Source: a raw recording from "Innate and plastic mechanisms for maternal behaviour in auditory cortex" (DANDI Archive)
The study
Virgin female mice are co-housed with a mother and litter and tested for pup retrieval. The authors image calcium in excitatory or inhibitory auditory cortex neurons while playing tones, pup distress calls, or calls morphed in tempo, to ask how much sensitivity to pup calls is innate and how experience and oxytocin shape it.

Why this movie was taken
It is one of many recordings made at successive stages (baseline, first retrieval, 24 h and 6 days later). Mouse NV54 (C57BL/6), imaged in vivo 24 h after her first retrieval. Two-photon imaging of a calcium indicator (type not stated) in excitatory neurons; a cell brightens as calcium rises with firing. One grey panel. Pup calls with changed intervals between syllables were played; the session label includes 61f, listed as a prototypical call, but sound times are not stored, so no brightening can be tied to a call. Excerpt of 59.14 s, 232 frames, about 0.26 s apart, from raw frames 579-812 of 2020. Three-frame running mean (0.8 s), light smoothing, fixed contrast, gamma 0.7; no motion or bleaching correction. Scale not recorded; the view may be rotated or mirrored. Not chosen for content; may be uneventful.

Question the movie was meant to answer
Which excitatory neurons change in brightness during a session of tempo-morphed pup calls at this stage, when, and for how long?

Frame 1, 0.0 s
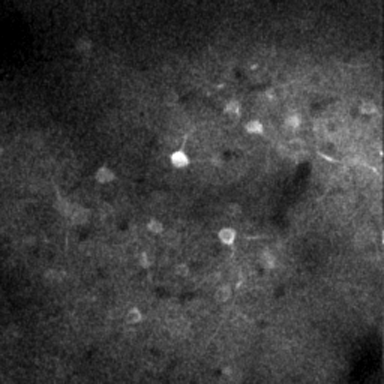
The excitatory neurons of this mother-experienced mouse's auditory cortex receive sound-driven input from the thalamus and from cortical neighbours. When they spike, voltage-gated channels admit calcium, which binds the indicator and brightens the cell. In other cortical work, calcium rises within a fraction of a second and the indicator's signal fades over about a second or more, so single spikes may be missed and bursts favoured. The experiment asks whether these neurons are tuned to the tempo of pup calls and whether a day of retrieval experience, perhaps with oxytocin, has altered that tuning.

About a dozen or more somata lie in this plane among a diffuse haze of neuropil, the mixed dendrites and axons. Several, including the one below centre with a short process, form rings because the indicator stays in the cytoplasm and out of the nucleus. The brightest soma is filled throughout and sends out a thin process, probably a dendrite. It may be firing, but strong expression, or indicator in the nucleus of an unhealthy cell, would look the same in one frame. Dark elongated gaps are probably blood vessels, or their shadows. Resting brightness is therefore only a baseline; activity must show as change within each cell.

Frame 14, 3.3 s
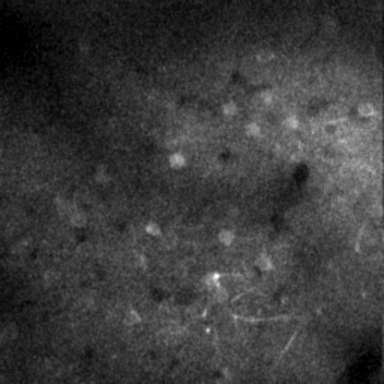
Different excitatory neurons are active at different times here rather than all together. The brightest soma dims over the whole interval and its process fades, so it was probably in the decay of a calcium transient, which argues against static or unhealthy labelling. The ring-shaped neuron below centre brightens to a peak at 0.5 s along with its processes, then falls over the next 1-2 s: a fast rise and slow decay, as expected when a short burst ends and calcium is pumped out and unbinds from the indicator. A large cell at the far left brightens with it, showing several processes by 0.5-0.8 s, and then fades too.

From 1.5 s a small spot below the ring cell lights and strengthens, and by 2.8 s thin processes appear nearby, probably active dendrites or axons. A soma left of centre brightens by 2.8 s. The ring also blurs into a disc and cells shift slightly, so a small focus change may contribute, although the opposite changes argue against focus alone.

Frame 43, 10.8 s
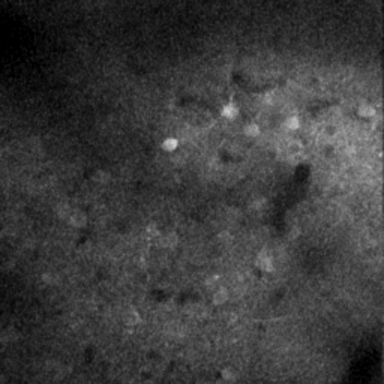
The excitatory neurons fire sparsely and at different times, with most neighbours staying near baseline. Between 5.1 and 5.9 s one soma in the upper cluster, dim at 4.6 s, flares along with its processes, as expected when a burst admits calcium into both soma and dendrites. It fades to near baseline by 9.5-10.8 s, while a small lower soma that lights with it is dim by 7.2 s, so it probably fired fewer spikes or cleared calcium faster.

An upper soma left of centre, indistinct before, appears by about 6.7 s with a short process, climbs in two steps to a peak near 8 s and is still bright at 10.8 s, suggesting more than one burst. The lower left-of-centre soma, lit since about 3 s, holds its level until about 8 s before fading, so it too probably kept firing. By 10.8 s another upper soma and its thin process, probably a dendrite, have brightened. The curved process below centre fades, relights by about 6.1 s and fades again after 7.7 s; this could be repeated activity in a neurite or a small change of focus.

Steady vessel shadows and neighbouring cells argue against focus change as the main cause. Sequential firing does not show that one neuron drives another.

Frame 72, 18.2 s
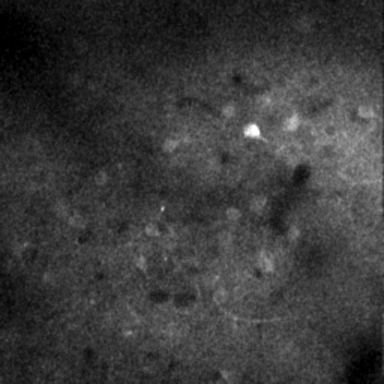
The excitatory neurons still fire sparsely, with three strong transients in succession. The upper-cluster soma that was rising at 10.8 s peaks near 11.5 s and fades over the next 2-3 s. Between 11.3 and 12.0 s a soma beside the paired vessel shadows, barely visible at 10.8 s, flares along a thick process and its branches, probably because a burst sent spikes back into the dendrites and opened calcium channels there. The fine branches are dark by 13.3 s, while the soma fades over the next 4-5 s; thin processes have more membrane per volume and so probably clear calcium faster. A far-left cell with radiating processes and several upper-right neurites also light at 12.0 s, which could reflect shared input, though most somata stay near baseline.

The upper soma left of centre decays by 13.3 s. A cell near the top edge lights with a curved process at about 14 s. The neuron that flared at 5.9 s fires again about 10 s later: it rises from 15.4 s and by 16.1 s is at full brightness, its processes reaching past the large vessel; by 18.2 s the processes have dimmed but the soma remains bright. The left-of-centre soma lights with it, and the curved neurite below centre relights at 16.9 s.

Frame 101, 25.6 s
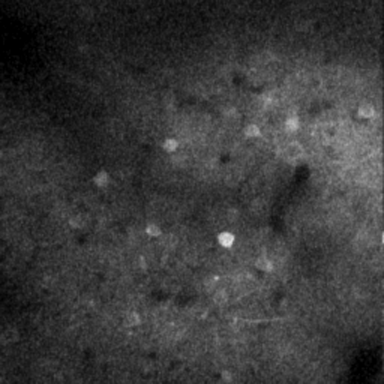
One excitatory neuron probably fires repeatedly or for longer here, rather than in a single burst. The central soma, in the position of the ring cell that fired at 0.5 s, first brightens at 19.5-20.2 s with processes beside and below it, sags slightly, then jumps between 21.8 and 22.5 s to the display ceiling, where it stays until about 24.5 s before falling. Its ring shape fills in at the second rise, perhaps through intense cytoplasmic signal or calcium entering the nucleus.

A triangular soma at the left and a cell at the right edge rise within about a quarter of a second of that jump, so these three may share an input or excite one another. Others are out of step: the upper-cluster soma decays to near baseline by 22.0 s, the left-of-centre soma flares at about 18.9 s and fades by 22.0 s, and the upper soma left of centre peaks at about 21.5 s.

The neurites beside the central soma are brightest at 20.0-20.5 s, with its first rise, and look continuous with it, so they are probably its dendrites. They do not relight at the larger jump, however, so a small tilt or another cell remains possible. The curved neurite's on-off signal could partly reflect small focus shifts.

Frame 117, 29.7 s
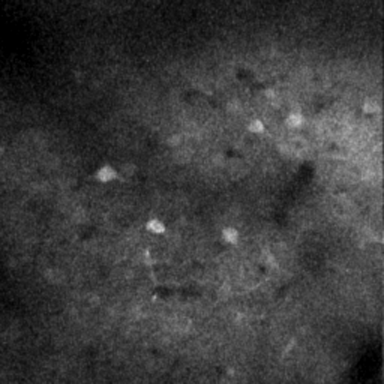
The excitatory neurons keep firing at staggered times, and some fire again before fully returning to baseline. From 25.6 s the upper-cluster neuron flares for a third time, again about 10 s after its last onset. Its processes light with it and halve within about 0.5-1 s, while its soma peaks at 26.6 s and takes somewhat longer, consistent with a brief burst whose calcium clears faster from thin dendrites. The left-of-centre soma rises alongside it and fades only partly.

The triangular cell at the left, still faintly bright at 25.6 s, flares at 27.1-27.6 s with tapering processes and decays slowly, while the upper soma left of centre sinks into the neuropil. The central soma dims until 26.6 s, then brightens again with the triangular cell at about 27 s before declining, so the two probably fired together once more and the long bright period is at least two episodes.

Its further drop at 29.7 s is less certain: vessels and cells shift together then, and a beaded process below the left-of-centre soma appears, so a focus change may contribute.

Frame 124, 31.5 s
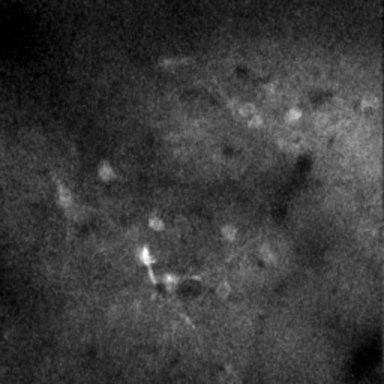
The imaged plane of cortex probably moves through the tissue here, as when the animal moves, so most of these changes cannot be read as firing. Cells and vessels together shift by up to roughly half a soma width. Between 29.7 and 31.5 s the paired vessel shadow below centre resolves into two rounder profiles, an upper-cluster soma dims as a ring-shaped neighbour emerges beside it, the curved neurite disappears, and an elongated far-left cell and neurites near the top edge emerge.

The beaded process beneath the left-of-centre soma brightens within half a second into a thick body with side branches reaching the vessel, and stays bright. It has the position and shape of the cell beside the paired vessels that flared at 12.0 s and faded while the vessels held steady. It is therefore more likely a neuron carrying a second calcium transient than a strongly labelled or non-neuronal perivascular cell entering focus, although movement probably shapes which branches appear. The left-of-centre soma, which brightened again until 30.2 s, dims by 31.5 s, through calcium clearance, defocus or both.

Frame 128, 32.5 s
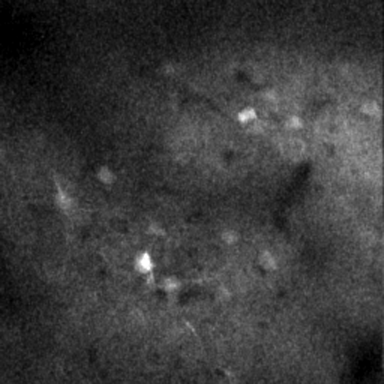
The cortex probably continues to move through the imaging plane, so successive slices of the same cells come into view and firing remains hard to separate from focus. Cells and vessels shift together, the paired vessel profiles below centre blur into irregular shadows, and the neurite near the top edge vanishes.

The bright perivascular structure loses its side branches and much of its thick process by 32.5 s, leaving a rounder body. This favours a soma with a process over an isolated dendrite. The far-left cell briefly shows thin processes radiating in several directions at 31.7-32.0 s, then they fade, as they did at 12.0 s; they are probably its dendrites, lit by a brief burst, crossing the plane, or both. The triangular cell to its right keeps fading from its own earlier flare.

The best candidate for firing is the ring-shaped upper-cluster soma, which brightens steadily and fills in while its neighbours dim. Calcium entry would explain this, but so would a section that misses the dark nucleus.

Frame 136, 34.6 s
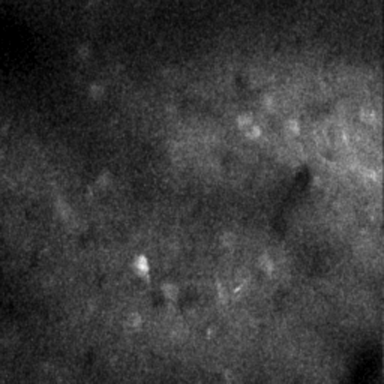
The imaging plane probably keeps drifting through the cortex, so cells still enter and leave view faster than their firing can be judged. From 33.3 s, two faint somata at the upper left and a ring-shaped one below the perivascular cell emerge, while the far-left cell and its dendrites fade by 34.6 s. A round bright spot below centre at 33.3-34.3 s dims in place, and just above it a short oblique neurite brightens until about 34.3 s; both are probably neurites crossing the plane or briefly active.

The ring-shaped upper-cluster soma that had filled in dims from about 33.3 s as its touching neighbour, the neuron that flared at 26.4 s, brightens to a small peak near 34.3 s. One calcium transient decaying while another rises would fit, but so would a tilt from one cell body to the next. A long neurite beyond the large vessel lights briefly, with the same ambiguity.

The perivascular soma stays bright until it dims at 34.6 s. Its persistence suggests prolonged calcium elevation; the late dimming coincides with a general blur, so it need not mean calcium clearance.

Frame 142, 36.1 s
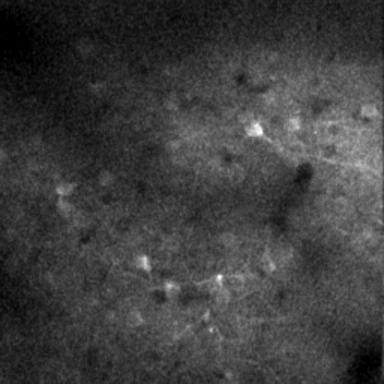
One upper-cluster excitatory neuron fires a burst at the end of this interval, the clearest since the tissue began moving. The lower of the two touching somata, the same neuron that flared at 5.9, 16.1 and 26.4 s, dims until 35.6 s, then flares between 35.8 and 36.1 s with a process running toward the vessel, as expected if spikes admit calcium into soma and dendrite. This is again about 10 s after its last onset. Its right-hand neighbour brightens only slightly as focus returns, so focus alone is a weaker explanation. The process points toward a long neurite beyond the vessel, but continuity is not shown.

The plane still shifts, however: the two upper-left somata fade, while a far-left soma and many thin neurites below centre emerge from 35.6 s. A compact bright spot there, with a horizontal process, could be a firing dendrite or a branch entering focus.

The perivascular soma keeps dimming even as nearby neurites sharpen, so general blur no longer explains its decline; calcium clearance or its departure from the plane is likelier.

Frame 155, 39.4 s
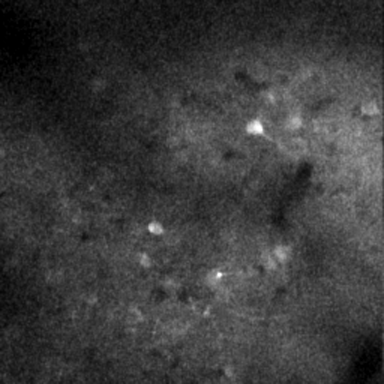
Three excitatory neurons probably fire in turn here, each with its own rise and decay. The upper-cluster neuron's burst is now well supported: its soma peaks at 36.6-37.1 s as processes light on both sides, the processes dim by about 37.9 s, and the soma decays slowly but stays bright at 39.4 s. Calcium probably clears faster from the thin dendrites, although a slight tilt could hide them too.

A soma below the large vessel brightens at 37.1 s, peaks near 37.9 s with a descending process, then fades into a broader patch. A ring-shaped soma left of centre, probably the cell that flared earlier, is faint at 38.4 s and bright by 38.9 s. Nearby cells and the vessel change little then, favouring calcium entry over focus, and its dimmer centre suggests a nucleus still largely free of indicator.

Some focus drift remains: the far-left soma gives way to short neurites, and the perivascular soma keeps dimming.

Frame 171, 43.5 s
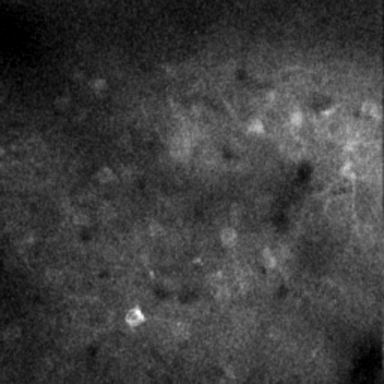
The excitatory neurons go from fading, separate transients to a new, strong one at the end of the interval. The left-of-centre soma is much dimmer by 40.2 s and nearly at baseline by 41.5 s, as expected when calcium is cleared after a brief burst. The upper-cluster soma declines far more slowly and rises slightly again near 42 s, still bright at 42.8 s, so it probably fired again. Branched neurites below and beside the centre light at 39.9-40.2 s and mostly fade within a second or so, while the compact spot beside them dims. They follow the paths of the processes that lit with the central soma at 20 s, yet that soma barely brightens now. This may be a dendritic transient with the soma nearly silent or out of plane, or activity in another cell's neurites.

Between 42.8 and 43.5 s a ring-shaped soma at the lower left flares from near invisibility, its dark nucleus suggesting calcium reported mainly from the cytoplasm. The central and triangular somata and a branched process to the right of the large vessel brighten more weakly at the same time. Shared input, perhaps sound or arousal, could recruit them together. The large vessel barely moves, but small structures change, so some focus shift remains possible.

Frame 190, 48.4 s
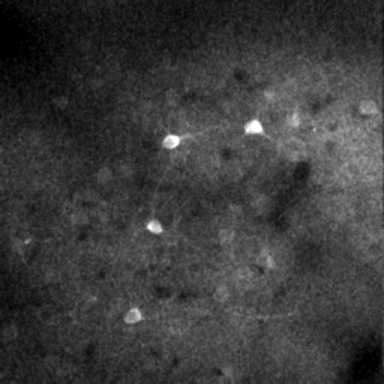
Four excitatory neurons now produce strong transients in turn while their neighbours stay near baseline, the clearest run of sparse, staggered firing so far. The lower-left soma fills in to a first peak near 44.5 s, with a thin process running beside it, dips, and peaks again near 46.1 s before declining slowly, suggesting a second bout of spiking. The upper-cluster neuron, its earlier transient much faded by 45.1 s, fires again about 10 s after its last onset: by 46.9 s its soma flares with processes on both sides, probably dendrites invaded by spikes, which then dim while the soma stays bright.

A left-of-centre soma lights by 47.4 s, and the one above it by 48.4 s with a process pointing toward the upper-cluster neuron. A thin vertical process between these two cells could belong to either. These alignments do not show connections. The large vessel and most resting cells stay steady, favouring calcium entry over focus.

Most of the right-hand neurites lit at 43.5 s have faded by 44.3 s. Staggered onsets could reflect different thresholds to shared input, or independent firing.

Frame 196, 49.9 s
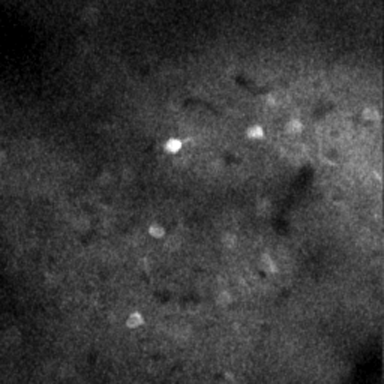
One excitatory neuron keeps a high calcium signal while the other three active cells clear theirs, so their activity overlaps without being synchronous. The upper soma left of centre fills in from a partial ring by about 48.6-49.2 s and stays at or near the display ceiling to 49.9 s. That suggests it went on spiking after its onset, though any further rise is hidden. The upper-cluster soma, the lower soma left of centre and the lower-left cell all dim, the last two showing darker centres again, as expected if cytoplasmic calcium is falling after their bursts.

The filled soma's long process is clear at 48.6 s but mostly a stub by 49.2 s, consistent with faster clearance from a thin dendrite. From about 49.4 s the cells shift together and curved vessel shadows emerge near the top, so focus probably contributes to later dimming and hides fine processes.

At 48.6 s a thin process also descends from this neuron toward the lower soma, so it too may be one of its dendrites.

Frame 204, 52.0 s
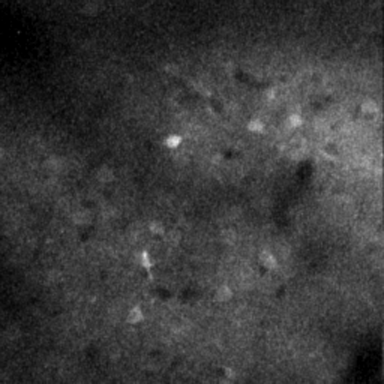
The four active excitatory neurons clear calcium together here, while another cell begins to fire. The upper soma left of centre, bright until about 50.2 s, dims gradually and loses its short process by 51.7 s, suggesting that its sustained firing has stopped or slowed. The upper-cluster soma falls to about the level of its right neighbour, and the lower-left cell fades slowly too. The lower soma left of centre drops abruptly between 50.2 and 50.7 s as cells and vessels shift together, so defocus probably exaggerates its decay.

Beside the paired vessels, the perivascular cell, faint until 51.7 s, flares by 52.0 s with a process descending toward the vessel. This is its third such flare, after those at 12.0 and 30 s. Its nearest neighbours barely change, favouring calcium entry. Fine structures near the top change at the same time, so a small focus shift could still contribute, and its cell type remains uncertain.

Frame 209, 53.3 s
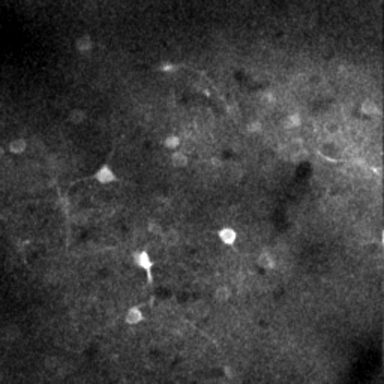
Several excitatory neurons now fire almost together, the most widespread co-activation so far. The triangular soma at the left, the ring-shaped central soma and the cell at the right edge, all faint at 52.0 s, brighten steeply from 52.2 to 52.7 s. These are the same three that rose together at about 22 s, now joined by the lower-left cell, which rises again from its partly cleared level, while the perivascular cell keeps climbing to 53.3 s. With running averaging, their true onsets may be sharper than they look. A repeated grouping suggests shared input, perhaps a call or an arousal change, or recurrent excitation.

The triangular soma lights with an ascending process and a leftward one, as expected if spikes carry calcium entry into dendrites. A bright spot and curved neurites near the top light at about 52.5 s too. The upper soma left of centre and the upper-cluster cell keep fading, and the large vessel holds still, so focus alone fits poorly, though faint far-left rings may be drifting into plane.

The perivascular cell's joint flare and its dendrite-like branches make an excitatory neuron its likeliest identity.

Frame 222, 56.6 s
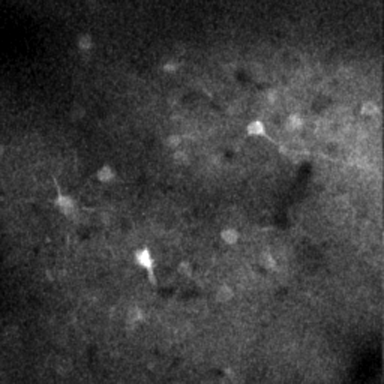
The co-active excitatory neurons clear their calcium at different rates, and then others fire. The central soma decays smoothly over about 3 s and the triangular one loses its processes by 54.8 s and keeps dimming, as expected after a short burst. The perivascular cell stays at the display limit throughout, which suggests repeated spiking or slow clearance, though any modulation at that level is hidden.

The soma that was brightest at 0.0 s, just below the upper soma left of centre, gives a small transient, peaking near 53.8 s and mostly gone by 55.6 s. A neurite beyond the large vessel brightens to about 54.5 s while the upper-cluster neuron is at baseline, so it probably belongs to another cell.

The far-left cell is bright by 55.6 s, with dendrites radiating in several directions. Fine processes near it and below the perivascular cell vanish after 53.3 s and return then, so focus shifts and comes back. Its soma is nonetheless much brighter than at 53.3 s, favouring firing.

Between 56.1 and 56.6 s the upper-cluster neuron flares again from near baseline, about 10 s after its previous onset, lighting a process toward the vessel. Its steady right neighbour supports another burst.

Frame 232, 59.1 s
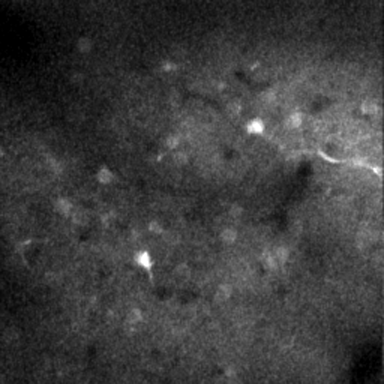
Several excitatory neurons are active here, some starting together, and their dendrites again dim before their somata. The upper-cluster neuron is at its brightest at 56.8-58 s, with processes on both sides at 57.1-57.3 s. Those processes are faint by 58.4 s, yet its soma is still bright at 59.1 s, as expected if calcium clears faster from thin dendrites. A cell below the large vessel brightens at 57.1 s, shows two descending processes by 57.3 s and fades to a broad patch by 58.4 s, repeating the pattern seen near 37.9 s and probably in the same neuron. The left-of-centre soma and the small soma that lit with the upper-cluster neuron at 5.9 s also brighten at about 57 s, more weakly, and fade.

At 58.6 s a curved neurite beyond the vessel lights, strengthening by 59.1 s. The upper-cluster cell's process is fading then, so the neurite probably belongs to another cell, perhaps outside the view. The large vessel holds still, favouring calcium entry, but curved vessel shadows near the top reappear, so focus may contribute.

The far-left cell loses its dendrites by 57.9 s, while the perivascular soma stays bright, its modulation hidden near the display limit.

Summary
Excitatory neurons in auditory cortex admit calcium when they spike, and the indicator reports this as a fast rise and a decay over seconds. Their activity here was sparse and mostly staggered, with one regular exception: the upper-cluster neuron flared from about 5.4, 15.6, 25.6, 35.8, 46.3 and 56.3 s, once every 10.2 s. A single central soma fired at 0.5 s, from about 19.5 to 28 s in several steps, and at 52.5 s. It rose together with the triangular and right-edge cells at about 22 s, and again at 52.5 s with the lower-left and perivascular cells too, perhaps through shared input or recurrent excitation. Left-of-centre and lower-left cells fired in turn at 43-50 s. The perivascular cell was bright around 12-15 s, 30-35 s and from 52 s to the end, at baseline between, so it is probably a neuron with prolonged activity. Tissue motion, strongest at 29.7-35.6 s, makes many changes there unreadable.

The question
Partly. The movie shows which visible cells brighten and roughly when, most clearly where neighbours and vessels stay steady. The central soma is above half its maximum for about 6-7 s from 22 s, and the upper-cluster soma for about 1.5-7 s per flare. The upper soma left of centre is bright for about 2-4 s per flare, and the perivascular cell for about 3 s, 5 s and at least 7 s. Durations include indicator decay and display clipping and are not spiking times. Without sound times the movie cannot show which call drove a cell, nor tempo tuning or an effect of retrieval experience.

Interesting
1. Upper-cluster flares recur every 40 imaging frames (10.2 s) in one neuron, a small lower soma often lighting with them; the motion has no such rhythm. In recordings of the same mouse before co-housing and six days after first retrieval, a neuron at about this position flares at the same spacing and at the same point of a 40-frame cycle counted from the start of the recording. This points to an event on a fixed schedule, most likely a repeated sound, rather than a slow arousal or vessel rhythm, and to a response present before pup experience. Confidence is high for the recurrence and moderate for sound as the cause, since equipment noise could share the schedule. Aligning traces to sound times and adding silent trials would decide it.

2. Processes repeatedly dim before their somata (26.4-28.4, 36.6-39.4, 46.9-48.6 and 57.1-59.1 s). Most somata are clipped at the display ceiling, but in the unclipped flare at 26.4 s the process halves within roughly 0.5-1 s and the soma in about 1.3 s. Thin dendrites may clear calcium faster, having more membrane per volume; in mouse visual cortex, indicator transients were likewise slower in somata than in dendrites (PMC6974354). I am fairly sure of the pattern, less of the mechanism, because small tilts hide thin processes. Fast multi-plane imaging with a calcium-independent structural marker would test it.

3. A curved neurite beyond the large vessel is bright at 0.0, about 34, 54.5 and 59.1 s, without an obvious parent soma. At 54.5 s the upper-cluster neuron, whose process runs close by, is at baseline, so the neurite is probably a dendrite or axon carrying activity from outside the plane. Confidence is low to moderate, since focus varies. A volume stack could trace it, and the marker could separate activity from defocus.

